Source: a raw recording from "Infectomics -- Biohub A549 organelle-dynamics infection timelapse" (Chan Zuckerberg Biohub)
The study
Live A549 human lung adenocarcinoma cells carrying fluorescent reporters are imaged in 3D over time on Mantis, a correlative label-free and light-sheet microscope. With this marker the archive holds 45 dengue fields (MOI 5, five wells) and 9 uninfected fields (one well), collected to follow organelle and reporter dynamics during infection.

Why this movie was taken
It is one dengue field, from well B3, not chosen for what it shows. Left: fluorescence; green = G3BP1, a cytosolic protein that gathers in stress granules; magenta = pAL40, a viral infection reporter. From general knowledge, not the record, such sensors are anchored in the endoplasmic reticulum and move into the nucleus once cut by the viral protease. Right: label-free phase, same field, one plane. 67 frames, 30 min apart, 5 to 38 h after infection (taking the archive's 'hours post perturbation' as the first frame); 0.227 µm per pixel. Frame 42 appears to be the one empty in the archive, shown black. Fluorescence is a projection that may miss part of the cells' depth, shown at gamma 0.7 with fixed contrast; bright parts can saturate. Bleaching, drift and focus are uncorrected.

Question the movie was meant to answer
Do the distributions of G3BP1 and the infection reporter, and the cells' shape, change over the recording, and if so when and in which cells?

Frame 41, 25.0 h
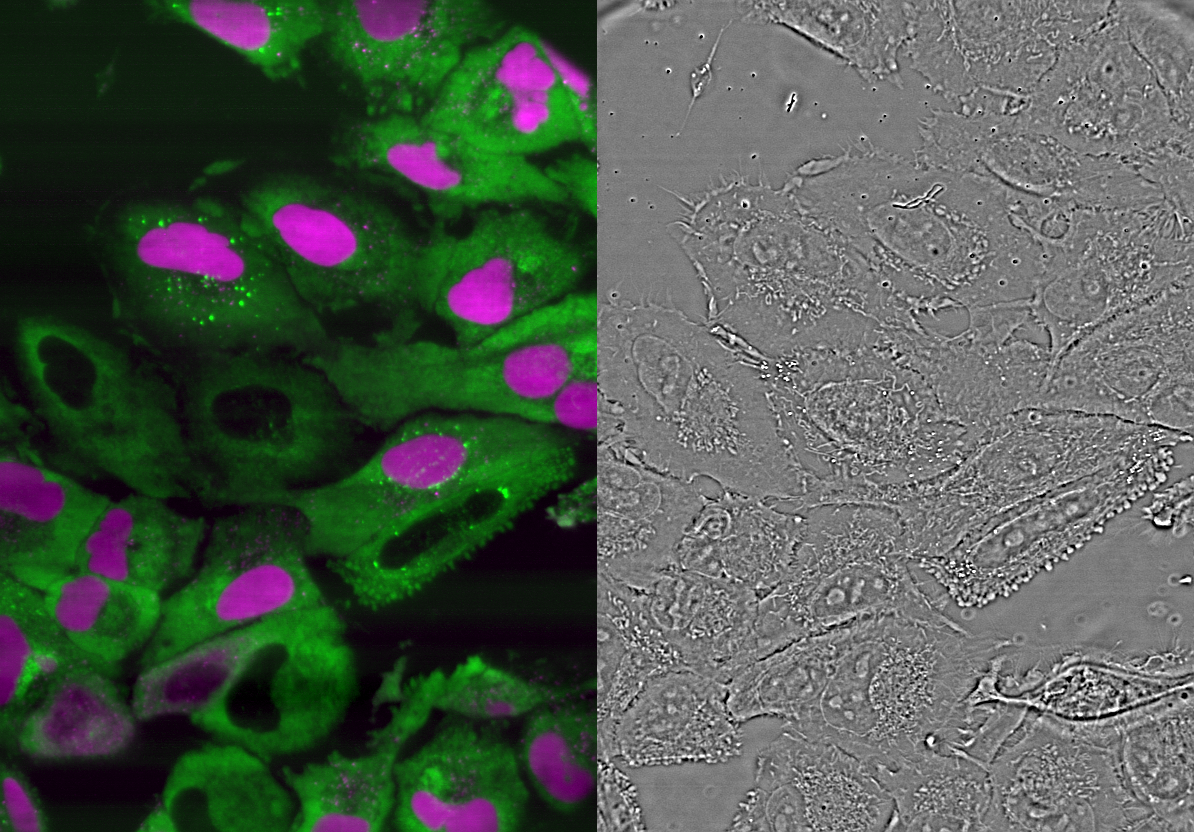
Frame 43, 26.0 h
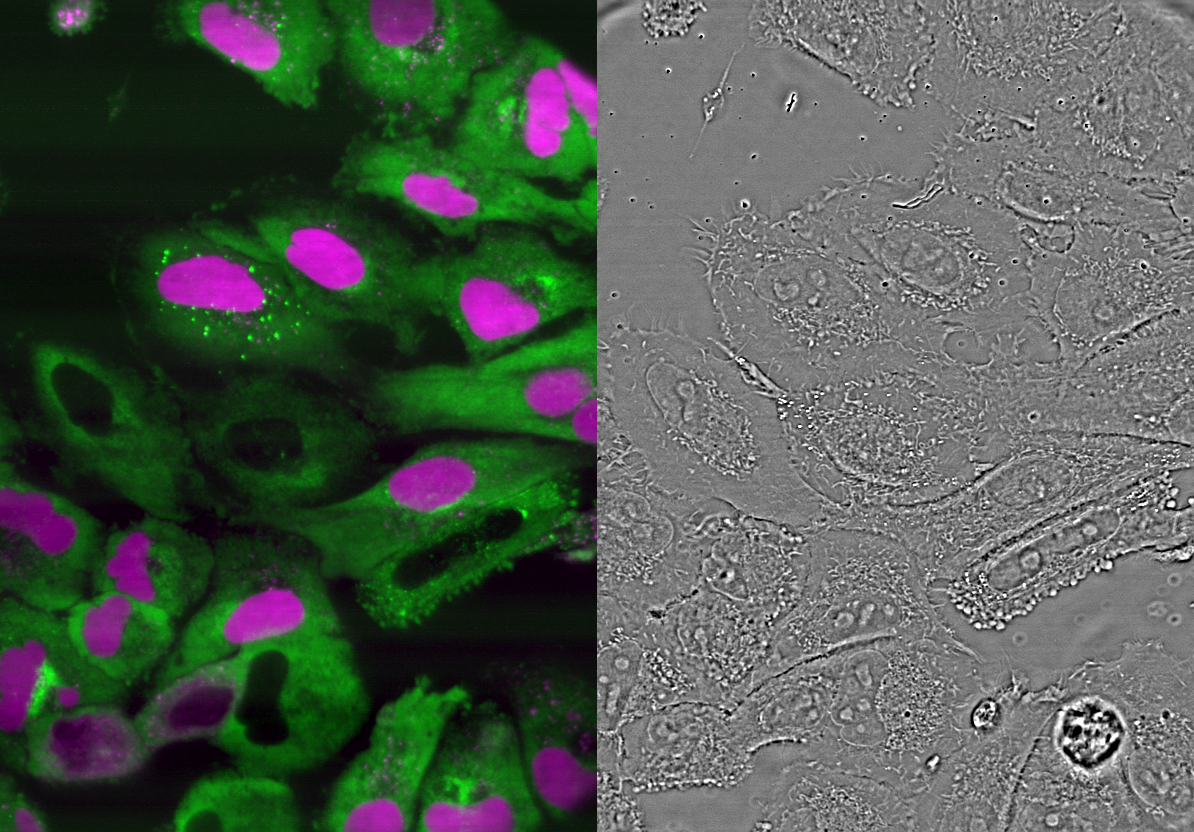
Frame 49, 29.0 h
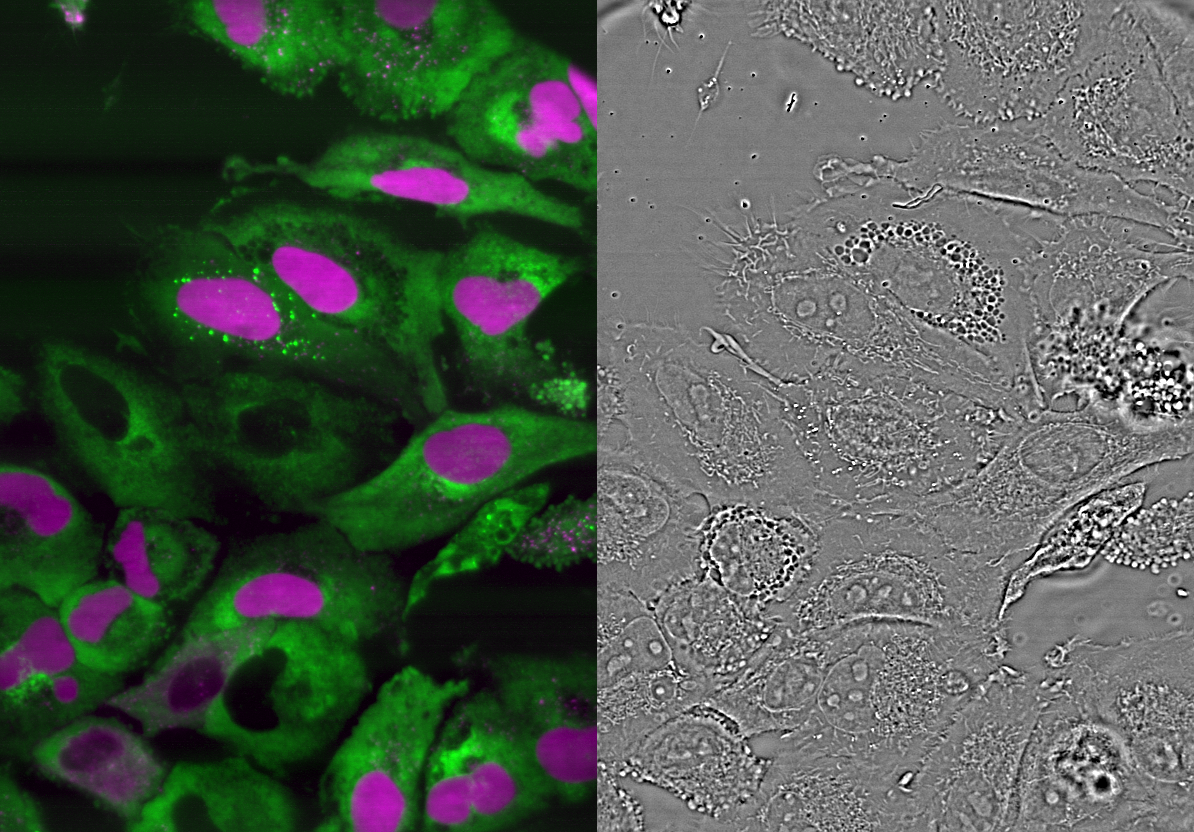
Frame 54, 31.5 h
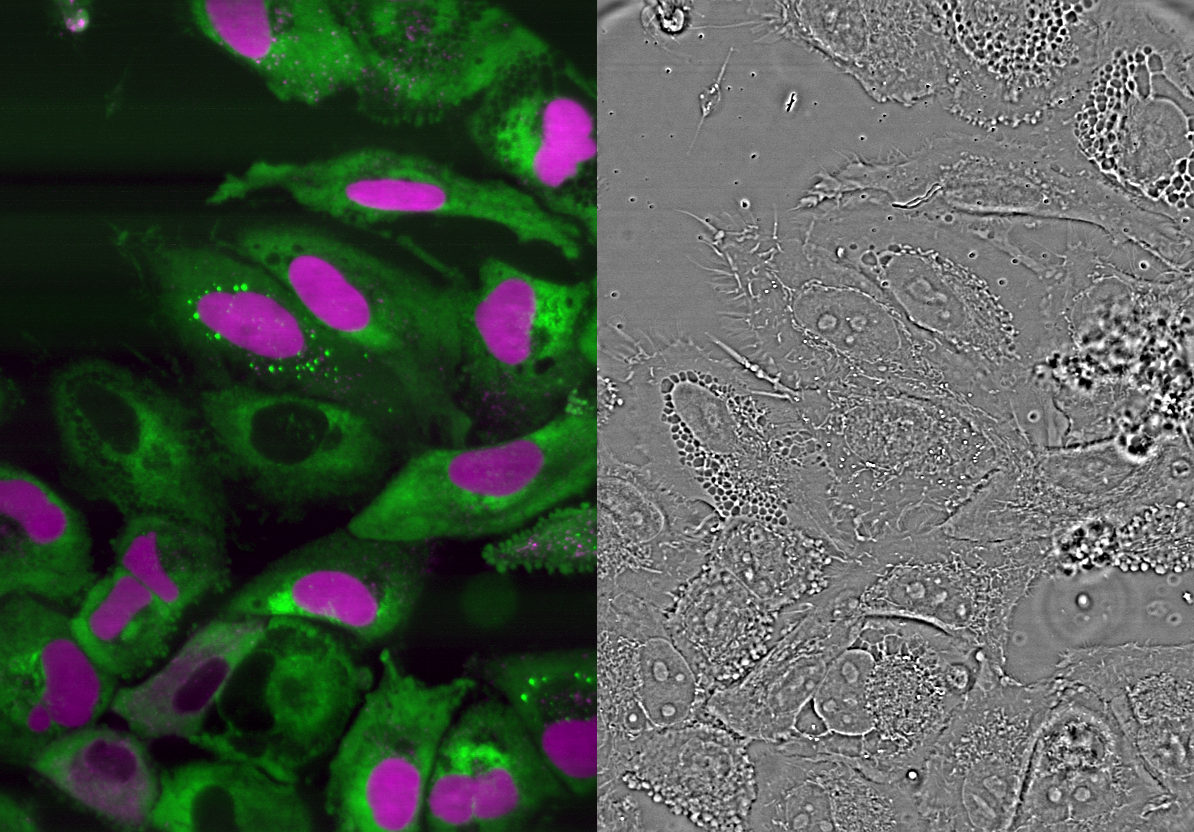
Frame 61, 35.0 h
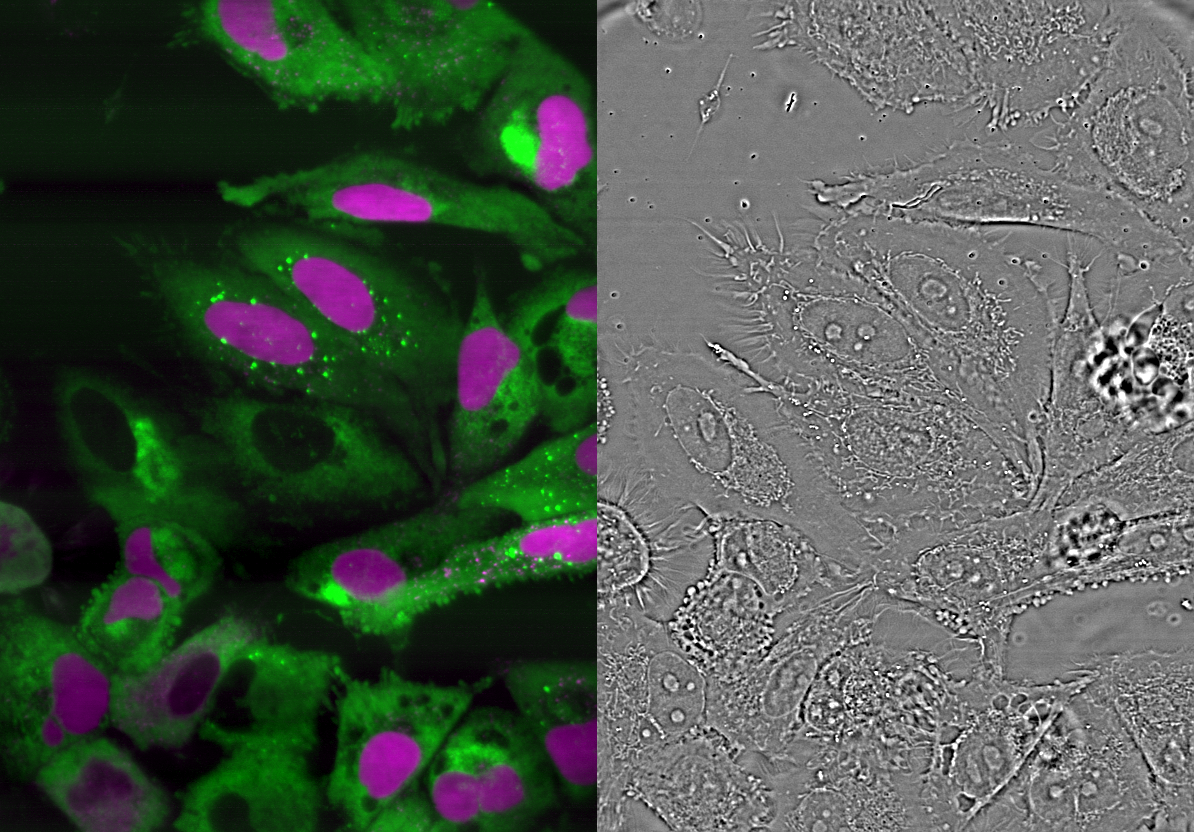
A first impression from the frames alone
Juxtanuclear G3BP1 patches sharpen as perinuclear vacuoles clear. Seen: four cells pass through a similar order. The lower central cell is vacuolated from 27.0 h, clear by 29.0 h, and has a compact G3BP1 patch by 30.0 h. The upper-right cell is vacuolated from 29.5 h, clear by 33.0 h, and its patch turns compact and very bright at the same time. The left dark-nucleus cell is vacuolated from about 30.5 h, clears between 34 and 35 h, and its faint patch sharpens. The smooth sister is vacuolated from 28.5 h, nearly clear by 31.5 h, shows a G3BP1 crescent at one nuclear pole by 32 h, and has foci by 34 h. Inference: membrane swelling and G3BP1 gathering may be two phases of one event, such as ER or endolysosomal swelling followed by collapse of membrane and bound G3BP1 toward the centrosome. Known from other work: G3BP1 also acts at damaged lysosomes, so a membrane-linked pool is plausible. The order is not universal: the large central cell formed a patch without obvious vacuoles. Vacuoles could also simply displace cytoplasm that refills afterwards.

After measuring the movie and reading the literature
G3BP1 patches tighten after vacuoles vanish, sometimes
Dengue-infected lung cells can fill with clear bubbles for a few hours and then empty again, and in 5 of 12 such cells followed, a patch of the stress-granule protein G3BP1 beside the nucleus clearly brightened as the bubbles vanished, while 2 changed only slightly and 5 did not brighten.

The link between vacuole clearance and G3BP1 sharpening is real in some cells but not general. Of 12 vacuolating cells followed to clearance in four dengue wells, 5 show a clear rise, 2 a slight one and 5 none. The identity of the patch and of the vacuoles cannot be tested: no membrane, centrosome or viral-RNA marker and no 3D stack is available.

Late in infection, A549 cells fill with a honeycomb of clear compartments and then empty again while still alive. All four cells named by the first reader do so, and vacuoles appear both in phase and as G3BP1-free holes; they clear at about 29, 33, 35 and 32 h. The episode occurs in three of three other dengue wells and was not seen in two uninfected fields from one well.

At clearance the patch peak steps up most in the lower central cell, the largest step in its record. A B1 cell also stands out (3 of 14 times), the upper right cell less so (5 of 20, saturated). The dark-nucleus cell and the sister are unremarkable in their own records, and an A3 cell falls. Swapping clearance times among the four main cells puts the true pairing first of 24; random times give p of 0.03 to 0.05. With hand-picked cells and autocorrelated traces this is suggestive only.

The first reader's order needs correcting. A patch is visible before vacuoles in eight cells, weakly in the lower central one. That argues against vacuole membrane dragging G3BP1 to the centrosome. Crowding and thickness remain possible contributors: magenta at the patch is flat in the lower central and upper right cells but rises in the sister, and the projection cannot exclude depth changes. It is unlikely to explain patches that vanish within one frame. The sister's patch nearly halves in 30 min and foci follow; the dark-nucleus cell's drops by nearly two thirds, with partial recovery and only faint dots. Neighbours stay bright in those frames, so focus and exposure are not the cause.

My reading, an inference at about 45%, is that G3BP1 sits in the perinuclear flavivirus replication region and that vacuolation is a separate swelling that can disturb it. The nearest opened paper places G3BP1 at Zika dsRNA sites in fixed cells; Zika vacuolation is known as paraptosis-like. New here is the live sequence, not found in ten searches.

Against me: three automatic patch counts failed to separate infected from uninfected wells, so control absence rests on viewing; one cell holds a patch without vacuoles; boxes and clearance times were set by hand.

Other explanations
1. Passive displacement, crowding, thickness or cytoplasm refilling as the main cause (about 25%). For: green is excluded from vacuoles; LD compacts while vacuoles enlarge; magenta also rises in SIS; projection only. Against: LC and UR brighten after vacuoles are gone with flat magenta; LC reaches about 10 times cytoplasm; SIS and LD patches vanish in 30 min.
2. Two largely independent late events sharing a time window (about 15%). For: exceptions in both directions, marginal p values, 5 of 12 without a rise. Against: true pairing ranks 1 of 24; LC step is the largest in its record.
3. First reader's version, vacuole membrane collapsing toward the centrosome with bound G3BP1 (about 10%). For: rise at clearance in 5 of 12. Against: patch precedes vacuoles in 8 cells; rims not visibly enriched; B1 b lower-left has a strong patch without vacuoles; several cells clear vacuoles and gain none.
4. Reporter overexpression aggregate or light damage (about 4%). For: tagged, possibly overexpressed protein; three automatic patch counts failed to separate dengue from uninfected fields. Against: not seen by eye in two uninfected fields.
5. Focus, bleaching or splice artefact (about 1%): neighbours do not change together.

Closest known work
NEAREST, PMC6613768 (opened in passages): Zika in Huh7, fixed at one day; G3BP1, diffuse in mock, colocalises strongly with dsRNA and partly with NS5. Same: G3BP1 gathered at flavivirus sites. Left as new: live dengue time course, its coincidence with reversible vacuoles, abrupt patch loss.
PMC10754076 (opened in passages): live Zika; ER concentrated into perinuclear main replication compartments of 50-300 um2. Differs: no G3BP or vacuole passage returned.
PMC9555206 (opened in passages): Zika-induced ER vacuoles/paraptosis in neural progenitors, citing massive vacuolisation in other cells. Same: virus-linked vacuolation. Differs: a route to death, reversal not described in the passages read, no G3BP1.
PMC4081823 (opened in passages): dengue-2 RNA colocalises with G3BP1 in puncta, Huh7, fixed at 24 h; little stress-granule induction.
PMC9640912 (opened in passages): live dengue ER reporter, perinuclear ER signal rises over 20-24 h; no vacuole result returned.
PMC10830107 (opened in passages): G3BP1 condenses viral RNA when translation initiation is limited.
PMC10686833 (abstract only): stress granules plug damaged endolysosomes; a lead only.
PMC13497286 (opened in passages): live G3BP1 granules with MHV and SFV, not flavivirus.

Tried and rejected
Automatic nucleus-sector tracking drifted into neighbours and background in LC and UR; replaced by hand-keyed boxes. Three automatic field-level patch counters did not separate dengue from uninfected fields; thick perinuclear cytoplasm probably triggers them, so absence of patches in controls rests on viewing. The vacuole index also counts dead cells and is noisy early. LD vacuole index and LD ratio after 35 h were discarded because the box leaves the cell. Field A2 was not opened (limit reached). Not runnable here: 3D patch contrast, markers, lag across 45 fields.

